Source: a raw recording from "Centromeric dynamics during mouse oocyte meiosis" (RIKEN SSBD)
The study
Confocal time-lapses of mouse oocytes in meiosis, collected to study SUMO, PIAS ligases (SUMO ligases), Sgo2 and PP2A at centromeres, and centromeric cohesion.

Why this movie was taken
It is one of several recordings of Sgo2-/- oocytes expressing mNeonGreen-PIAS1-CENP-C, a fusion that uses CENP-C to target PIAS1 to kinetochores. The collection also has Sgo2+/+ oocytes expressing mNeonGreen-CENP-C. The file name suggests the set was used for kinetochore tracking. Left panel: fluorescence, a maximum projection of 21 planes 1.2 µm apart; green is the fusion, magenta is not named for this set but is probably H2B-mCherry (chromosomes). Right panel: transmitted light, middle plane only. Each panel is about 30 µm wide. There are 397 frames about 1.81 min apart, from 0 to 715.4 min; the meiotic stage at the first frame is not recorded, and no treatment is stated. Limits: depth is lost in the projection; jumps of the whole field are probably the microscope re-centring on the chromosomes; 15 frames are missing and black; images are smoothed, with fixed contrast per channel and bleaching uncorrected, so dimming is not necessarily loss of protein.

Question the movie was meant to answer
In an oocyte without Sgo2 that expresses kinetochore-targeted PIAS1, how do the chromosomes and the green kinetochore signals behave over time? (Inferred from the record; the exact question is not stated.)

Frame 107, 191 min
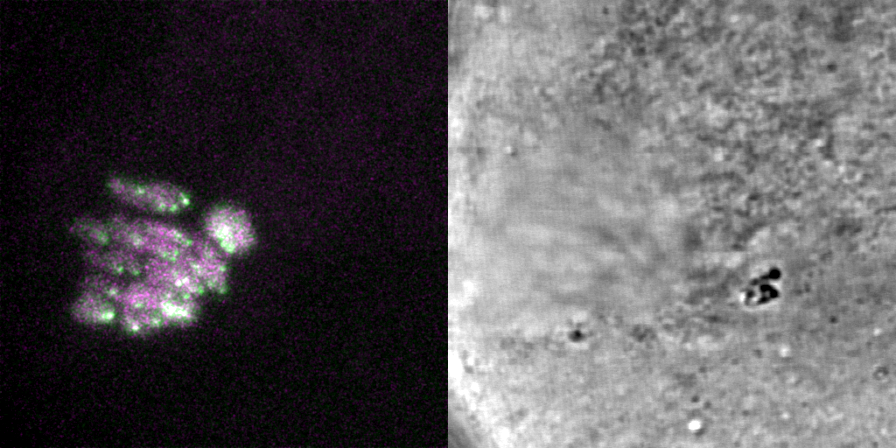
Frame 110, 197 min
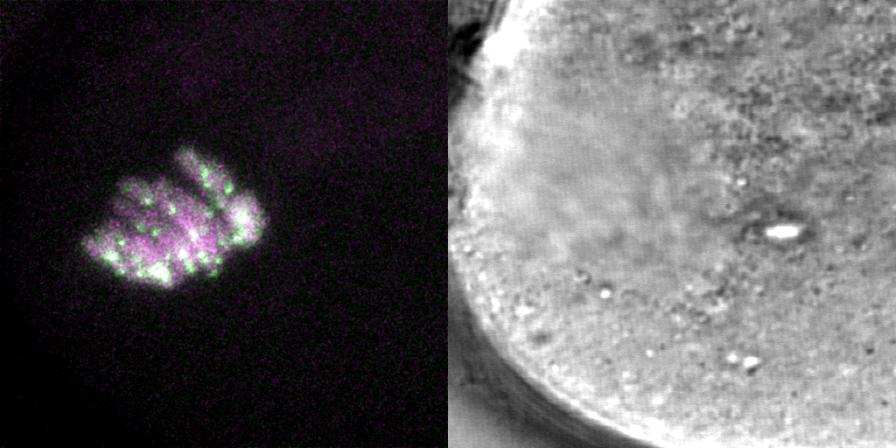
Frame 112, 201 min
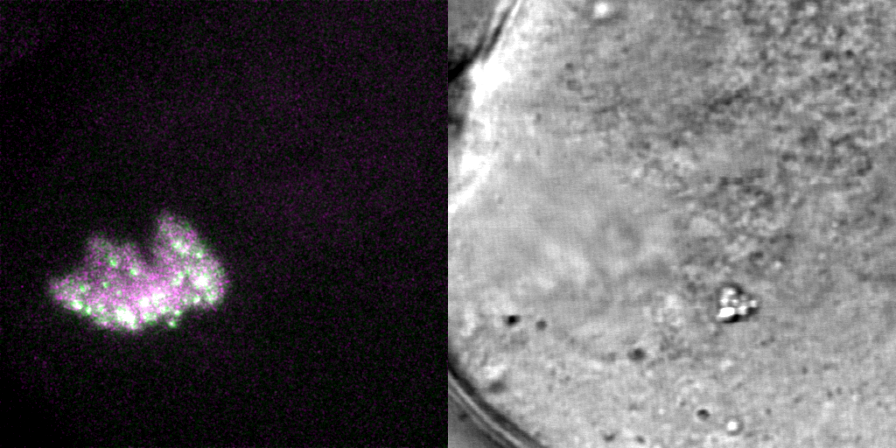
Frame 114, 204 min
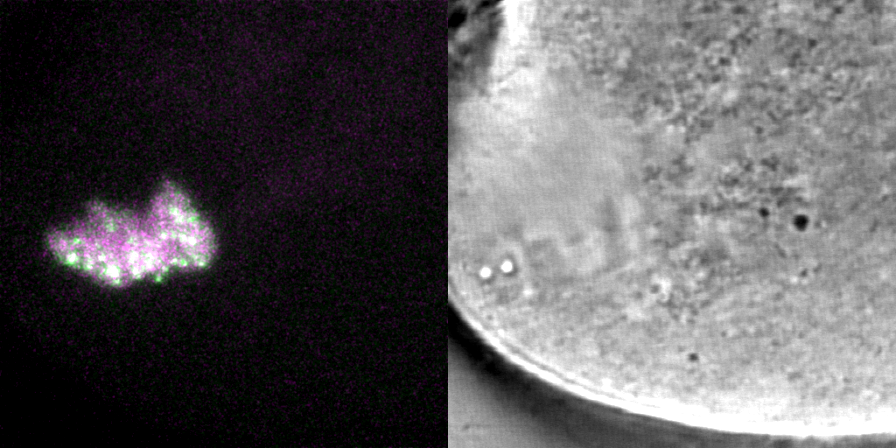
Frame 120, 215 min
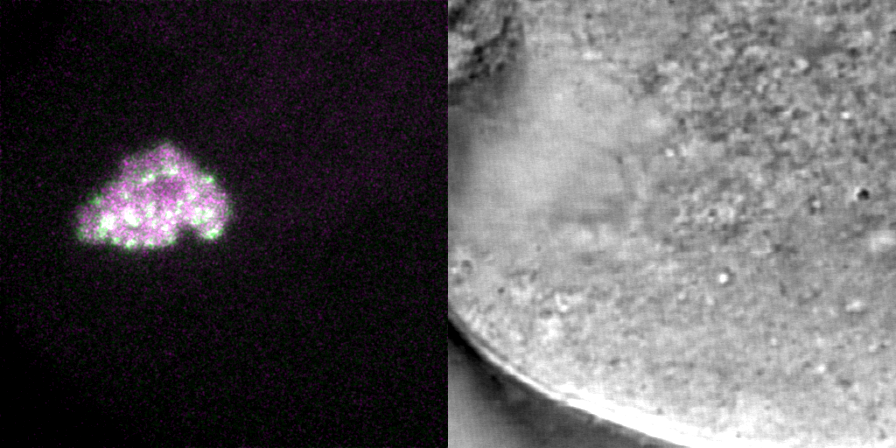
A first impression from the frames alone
The kinetochore-targeted PIAS1 fusion floods the chromosome arms at anaphase I and retreats to foci as meiosis II begins. Seen: until 163 min the arms show almost only the chromatin marker, with sharp PIAS1-CENP-C foci. At 182-224 min whole chromosomes carry the fusion. By 240-266 min the arm signal falls and discrete foci return. The notes put the arm-to-chromatin ratio at about double within roughly 10 min of anaphase onset, and back to its starting level near 251 min. Established: CDK1 activity drops between the two divisions and rises again for meiosis II. Inference: CENP-C or PIAS1 chromatin binding may be blocked by CDK1 phosphorylation, or SUMO-rich anaphase chromatin may recruit PIAS1. A reversible cycle argues against simple bleed-through or compaction. If the ligase really covers the arms, it is no longer a purely centromeric perturbation at the time separase acts.

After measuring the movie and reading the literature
Kinetochore-targeted SUMO ligase transiently coats whole chromosomes between divisions
In four of four mouse eggs lacking Sgo2, filmed in one session, a SUMO ligase fused to a kinetochore protein spreads over the chromosome arms around the time they separate in the first meiotic division, stays for a little over an hour, and then falls away as the second division begins.

What is missing comes first. No recording opened shows CENP-C alone at anaphase, no CDK1 or SUMO readout exists, and only projections are available. Cause is therefore untested.

Mouse oocytes divide twice with no interphase between. In these Sgo2-null cells PIAS1, a SUMO ligase, was tethered to kinetochores through CENP-C. The reader noticed that arms turn green at first anaphase and clear as meiosis II begins. This is real, in four of four oocytes from one session.

With foci masked, the main movie's arm green-to-chromatin ratio is 0.34 while homologs begin to part (frames 94-95), reaches 0.83 by frame 102 and is back to 0.33 at about 249 min. All four rise 2.1 to 2.3-fold and stay above half-height for 65-72 min. All four fall. Two regain their earlier level, one ends slightly above it, and one cannot be followed because polar-body chromatin enters view.

Could processing make this? Gamma and clipping do not: unsaturated frames show the full rise. Compaction does not: arm magenta is unchanged while arm green doubles between frames 93 and 99. Bleed-through does not: in L6 the polar-body mass reads about 0.1 beside oocyte chromosomes mostly at 0.4-0.8. Projection does inflate integrated signal, since magenta rises too, by up to 1.5 times; normalised, chromosome green still gains 1.5 to 1.8-fold in three movies. Haze from foci in other planes is not formally excluded without the z-stacks.

The reader's inference needs narrowing. In the two movies viewed frame by frame, the rise follows visible separation by one or two frames. In the other two, separation was judged from mask width, and one was already creeping upward. So these data do not show a ligase covering the arms when separase first cuts; they show it there in late anaphase, telophase and until meiosis II entry.

The favoured cause is a CDK1-dependent block on chromatin binding, lifted and then restored. The nearest paper opened, on Repo-Man in somatic mitosis, shows that logic for another protein. Recruitment by SUMO is a live alternative. Either half of the fusion could be the binder. Sgo2 loss and overexpression are uncontrolled.

The probable source, Ding et al. 2018, was found only as a citation; it may already show the pattern. What is left as new is modest: this fusion, in meiosis, with reversal at the second division, and a practical warning that a centromeric tool is not confined to centromeres in the window under study. Decisive tests: CENP-C alone and untethered PIAS1 through anaphase I, and acute CDK1 inhibition in metaphase I.

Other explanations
1) SUMO on anaphase chromatin recruits PIAS1 (about 25%; can coexist with CDK1 control). No SUMO readout.
2) Redistribution from kinetochore foci or faint spindle-pole bodies (about 10% as main source). For: focus contrast drops, and polar green bodies fade within about 2 frames of anaphase in 2 of 2 movies inspected (main, L6). Against: chromosome green normalised to magenta still gains 1.5-1.8x; the bodies are faint and similar ones occur with CENP-C alone. A cytoplasmic source is not established: cytoplasm green dips in the rise but magenta cytoplasm dips too and green partly recovers during the plateau.
3) Projection geometry, overlap or compaction (about 5%): contributes to integrated values, but G/R changes at unchanged magenta and on separated chromosomes.
4) Magenta-to-green bleed-through (about 2%): about 0.1 G/R at most in L6.
5) Focus change, bleaching or magenta loss (about 3%): arm green itself doubles, then falls.
6) Sgo2 loss or overexpression as a condition for it: not excluded; every positive cell is Sgo2-/- and expresses the exogenous fusion.

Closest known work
Nearest opened: PMC3480639. Repo-Man is kept off chromatin by CDK1-cyclin B phosphorylation and returns abruptly to bulk chromatin at anaphase onset. Same: timing and pattern. Differs: another protein, somatic mitosis, no re-entry into a second M phase. What is left as new: this fusion, mouse meiosis, and reversal at meiosis II entry.
PMC12436617 (opened): cites Ding 2018 for SUMO/PIAS in cohesin maintenance after anaphase I, and the proposal that CDK1 recedes only partly between divisions. The passages read give no PIAS localisation.
PMC9194678 (opened): SUMO and PML around mouse oocyte chromosomes; the passages read describe no PIAS1 anaphase loading.
PMC4268692 (abstract only): C. elegans chromatin SUMO conjugates fall in anaphase, the opposite phase.
PMC7438335 (abstract only): BAF released by mitotic phosphorylation, restored to chromatin at exit.
PMC11879092 (abstract only): DNA-binding regions beside the plant CENP-C motif.

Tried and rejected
Bleed-through, compaction, saturation and bleaching were tested and rejected as main causes. A CENP-C-only control at anaphase was sought; neither recording opened reaches it. Spindle-pole bodies as the source: too faint, and present with CENP-C alone. My first statement that integrated chromosome green doubles was narrowed to 1.5-1.8x after normalising to magenta. The statement that the rise follows separation was narrowed to 2 of 4 seen directly. L6 after about f170 was not used for recovery. A check failed and was rerun as a check. Two searches were refused, so PIAS1 mitotic phosphorylation was not searched.

